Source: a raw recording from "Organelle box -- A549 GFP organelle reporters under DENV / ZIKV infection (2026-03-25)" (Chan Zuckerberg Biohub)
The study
Live A549 human lung adenocarcinoma cells, each well carrying one GFP-tagged organelle marker (NPM1, H2BC21, ACTB, SLC3A2 or G3BP1), were imaged in 3D every 6 h on a spinning-disk confocal in two uninfected wells, a Dengue-virus well and a Zika-virus well.

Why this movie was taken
It is one of 9 Dengue-well fields (well C4) with the SLC3A2 marker, in a collection made to follow organelle markers over time with and without virus; nobody chose it for what it shows. Left panel: SLC3A2-GFP, a plasma membrane marker, as a maximum projection that may not span the full cell depth (gamma 0.7; the brightest parts can saturate). Right panel: label-free phase of the same field, one plane, reconstructed from brightfield. Four frames, at 0, 6, 12 and 18 h after the first; filming began a few hours after virus was added, dose not given. 0.353 µm per pixel. No channel reports which cells are infected. Cells can move, divide or detach unseen between frames. No correction for bleaching, drift or focus was added. Fields of one well may overlap and are not independent replicates.

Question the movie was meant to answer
Do the distribution and brightness of SLC3A2-GFP, and the shape, number and arrangement of the cells, change over 18 h in a Dengue-virus well, and does any change differ from that in uninfected and Zika-virus wells?

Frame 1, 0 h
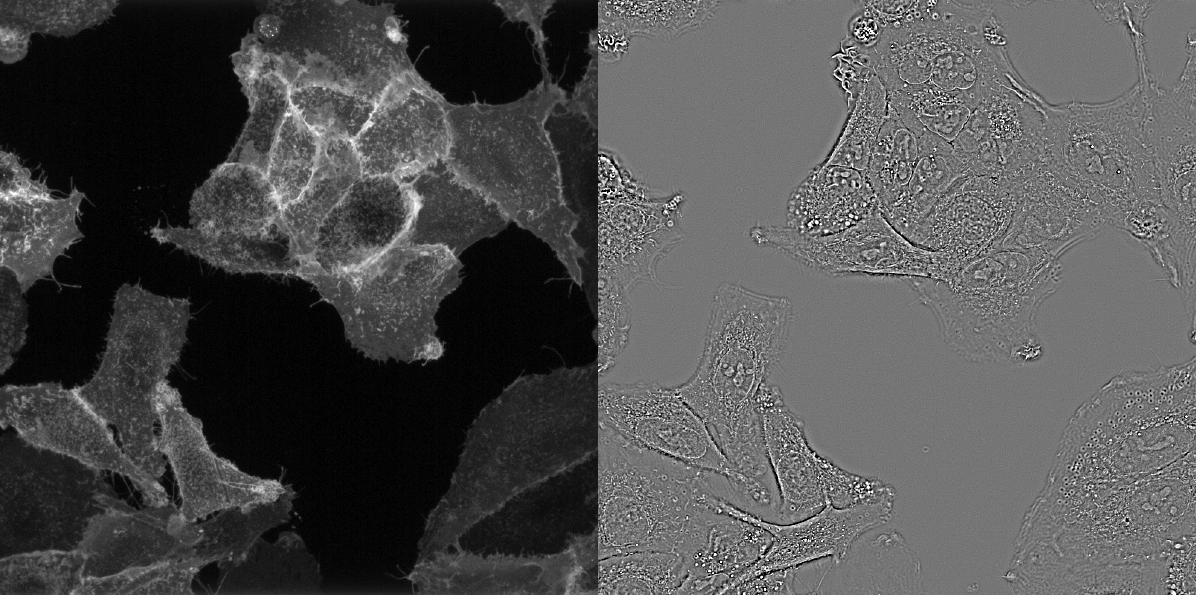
These A549 lung carcinoma cells carry GFP on SLC3A2 (CD98hc), a single-pass glycoprotein that escorts amino acid exchangers such as LAT1 and xCT to the plasma membrane and, in other work, also binds β1 integrins (PMC10562705). The marker therefore outlines the cell surface while reporting on a protein tied to nutrient uptake and adhesion. Dengue virus enters by endocytosis and copies its RNA on remodelled ER, so the experiment asks whether that burden eventually alters SLC3A2 delivery, cell shape or survival.

For now the cells look largely healthy and attached, growing as islands that cover about 60% of the field. SLC3A2 is mainly at the surface: it is strongest along cell-cell contacts, where two upright membranes add up in projection, and it decorates short rods and dots over the cell tops, probably microvilli, and fine filopodia or retraction fibres at free edges. Crowded cells in the central island are brighter than the flat, spread ones, probably from height and folding as much as expression. One domed cell has a dim centre, perhaps because its top lies outside the projected depth. Phase shows intact nuclei with nucleoli. One compact cell at the central island's edge already has a bubbly, blebbed margin around an intact nucleus, so surface blebbing is present from the start. The small crinkled bodies at island edges are probably folded, retracting lamellae or remnants; uninfected wells have them too. Nothing here identifies infected cells, and a few hours is early for visible damage.

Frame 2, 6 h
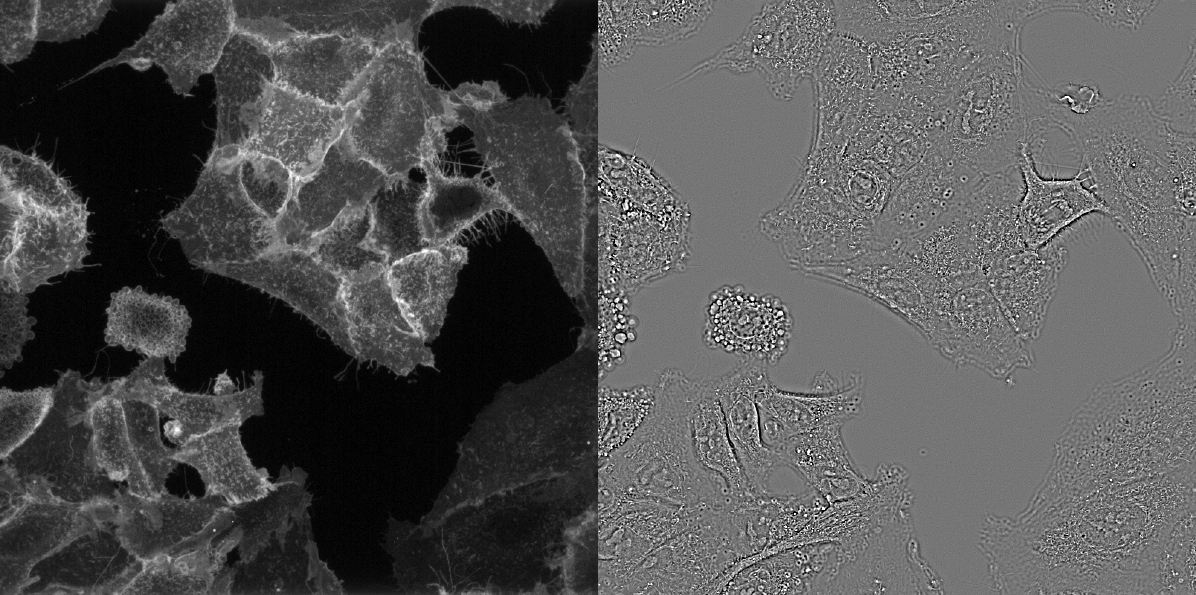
The cells remain motile and spread into open substrate, covering about 69% of the field against 60% at the start, and keep most SLC3A2 at the surface while remodelling their contacts. The central island has new borders, and the domed cell can no longer be identified; it may have flattened, moved or divided. Most of the island's cells now look broad and low, still outlined at junctions and studded with microvilli-like rods, with no obvious shift of marker to an internal pool.

At the island's flank, one cell has contracted to a compact body fringed by long fibres. These are probably retraction fibres, membrane tethers left at adhesions as actomyosin pulled the edge in, and gaps have opened beside it. Its dim centre may again be a top beyond the projected depth.

Between islands sits a compact cell covered in SLC3A2-lined blebs about 3 µm wide, close to where a spread, nucleated cell lay at 0 h, and a second blebbed cell sits at the left margin. Blebs form where membrane lifts off the actin cortex, in apoptosis but also in healthy cells finishing division or not yet firmly attached (PMC6414319). The first cell keeps a round nuclear outline with nucleoli-like bodies in phase, without fragmentation, which favours a poorly spread living cell, though early apoptosis is not excluded. Similar blebbed cells with intact nuclei, some in pairs that may be recent daughters, occur in an uninfected well at this time, so the state is not specific to Dengue.

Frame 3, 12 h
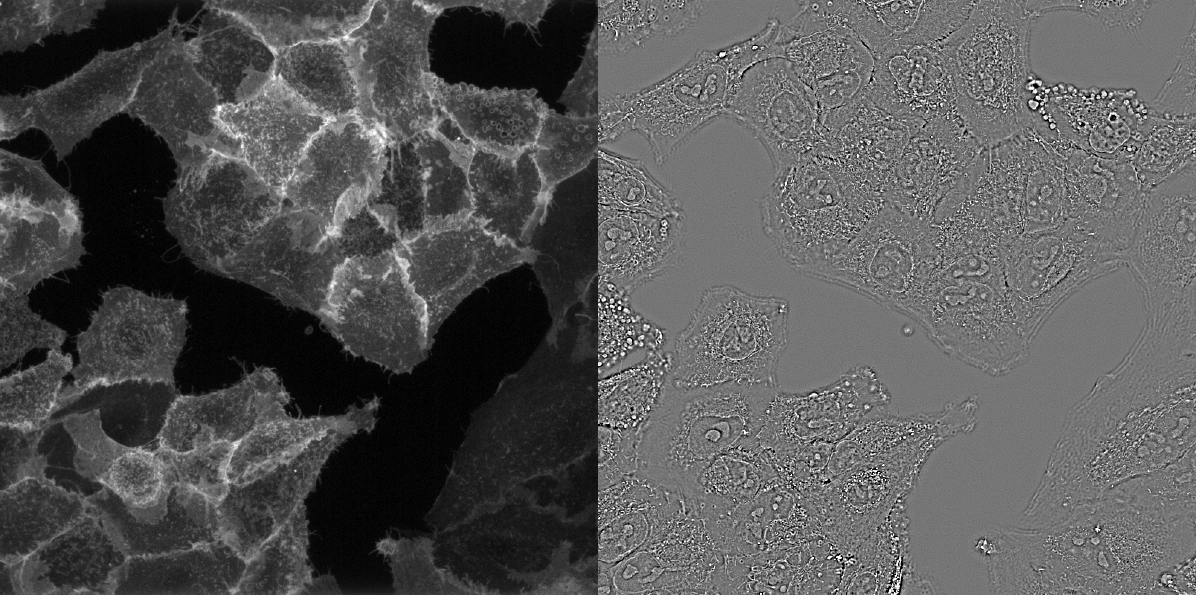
The cells are mostly spreading and closing gaps, now covering about 78% of the field, and keep SLC3A2 along contacts and on microvilli-like rods with no clear internal build-up. Where the blebbed cell sat between islands, a flat, nucleated cell now lies with rods and fine edge fibres. It is probably the same cell, re-attached with its blebs reabsorbed, which would argue against apoptosis; a neighbour could also have moved in. Beside it, a cell visible in phase carries little marker, so surface SLC3A2 varies between neighbours through expression, thickness or both.

The compact, fringed cell is no longer distinguishable, and joined cells fill its place, so that contraction was probably reversible or the cell was replaced.

At the central island's upper flank, another cell is now blebbed: bright spheres in phase line its free edge, and over its top SLC3A2 forms closed rings 2-3 µm wide with darker centres, like the blebs seen at 6 h viewed from above. A neighbour shows a few similar rings. The marker therefore lies on the bubble walls, as expected if the plasma membrane itself is lifting off its cortex. One or two dark-cored bodies beside its intact nucleus may be true vacuoles or lipid droplets, but they carry no matching marker ring. At the left margin the cell that blebbed at 6 h has spread further while still covered in rings. Such bubbly cells also occur in uninfected wells, so they do not identify infection, and widespread cell loss is not evident.

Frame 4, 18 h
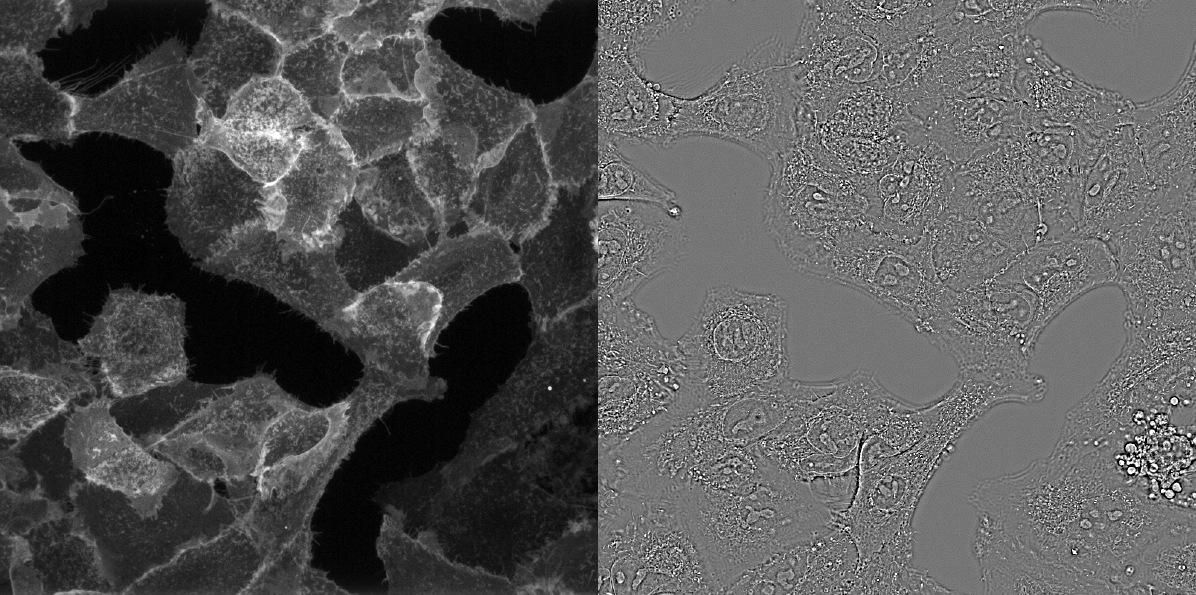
The cells have kept migrating and joined their islands: the lower island's elongated cell now meets the central island's tip across a thin, SLC3A2-lined bridge, and cells cover about 80% of the field. Their concave free edges suggest actomyosin tension between adhesions, so motility and contact formation persist at 18 h.

In the central island, two compact domed cells share a strongly marked border and dense surface rods where one bright, polygonal cell lay at 12 h. They are probably recent daughters, though no division was caught and a neighbour could have crowded in. Their marker is about 40% brighter than that cell's was, which height, folding and overlap may explain better than new SLC3A2. Broad neighbours remain dimmer, and no clear internal pool has formed.

Where the blebbed cell stood at the upper flank, a flat cell with microvilli-like rods and only a few beads along its free edge now lies, and the ring-covered site at the left margin is likewise occupied by flat membrane. Both cells probably reabsorbed their blebs, unless neighbours replaced them.

At the right margin, a new cluster of round bodies 3-5 µm wide lies over the broad, dim cells. It carries only faint marker, and the SLC3A2 layer around it has ragged gaps, with bare substrate beside it. It is probably a dying or fragmented cell, perhaps partly above the projected depth. Comparable granular clusters occur in an uninfected well, so one among intact, nucleated cells is not evidence of virus killing.

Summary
These A549 cells behave as a motile, loosely epithelial sheet that fills its space: they cover about 60, 69, 78 and 80% of the field at 0, 6, 12 and 18 h. SLC3A2, which escorts amino acid exchangers and in other work binds β1 integrins (PMC10562705), stays mainly at the cell surface, strongest at contacts and on microvilli-like rods. At 0 h the cells form islands separated by open substrate, and one compact cell is already blebbed. By 6 h they have rearranged their contacts; one cell has contracted and left probable retraction fibres, and a compact, blebbed cell with an intact nuclear outline sits between islands. By 12 h neither is recognisable: joined cells occupy the first site and a flat, nucleated cell the second, while another cell has blebbed at the central island's upper flank. By 18 h a flat cell occupies that site too, the central and lower islands meet across a narrow bridge, two compact, strongly marked cells lie where one lay before, and a cluster of round bodies, probably a dying cell, lies at the right margin. Most cells remain attached and nucleated, so contraction, blebbing, re-spreading, migration and probable division explain the changes more simply than progressive virus damage.

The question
Partly. Across all four frames, SLC3A2 keeps its surface and junctional pattern, with no clear internal pool. Mean marker per covered area changes by no more than about 6%. It rises about 11-14% in a second Dengue field, 10-12% in a Zika field and 6-36% in three uninfected fields from two wells, depending on how the cell area is drawn. The steadier Dengue signal could therefore be a small difference, but the ranges touch, crowding differs, fields are not independent, and projection depth and bleaching are uncorrected. Covered area grows by about a third here and in the other Dengue field, about a quarter in the Zika field, and by 37-84% in the uninfected fields, which began at different densities. Visible nuclei increase by eye from roughly 25 to 35, through division, immigration or both, so no net loss is seen. Blebbed, contracted and bubbly cells, and probable dying clusters, also occur in uninfected fields. No Dengue-specific change is shown, and no cell is known to be infected.

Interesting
1. A blebbed cell at 6 h is followed by a flat, nucleated cell at the same place at 12 and 18 h, and two other blebbed cells are followed by flat ones. Reversible blebbing of poorly attached or newly divided cells is likelier than apoptosis, with moderate confidence, because the best-resolved nuclei stay intact and uninfected wells show the same blebbed cells; replacement by neighbours remains possible. Imaging every 5 to 10 minutes with a caspase-3/7 reporter and a nuclear label would decide.

2. The bubbly cell at 12 h carries SLC3A2 as closed rings 2-3 µm wide, so its bubbles are probably plasma membrane blebs seen from above rather than marker-poor internal vacuoles. One or two dark-cored bodies near its nucleus may be true vacuoles or lipid droplets. An optical section series with an actin cortex marker and LAMP1 or a lipid dye would separate them; NS3 or dsRNA staining in infected and control wells would test any link to Dengue.

3. Neighbours differ strongly in SLC3A2, and the broad cells at lower right are dim from 0 h onward. Their early dimness, shared by broad cells in uninfected wells, favours existing differences in expression or thickness over late virus-induced loss, with moderate confidence. Full-depth volume measurements, surface CD98 antibody and infection staining could separate these causes.

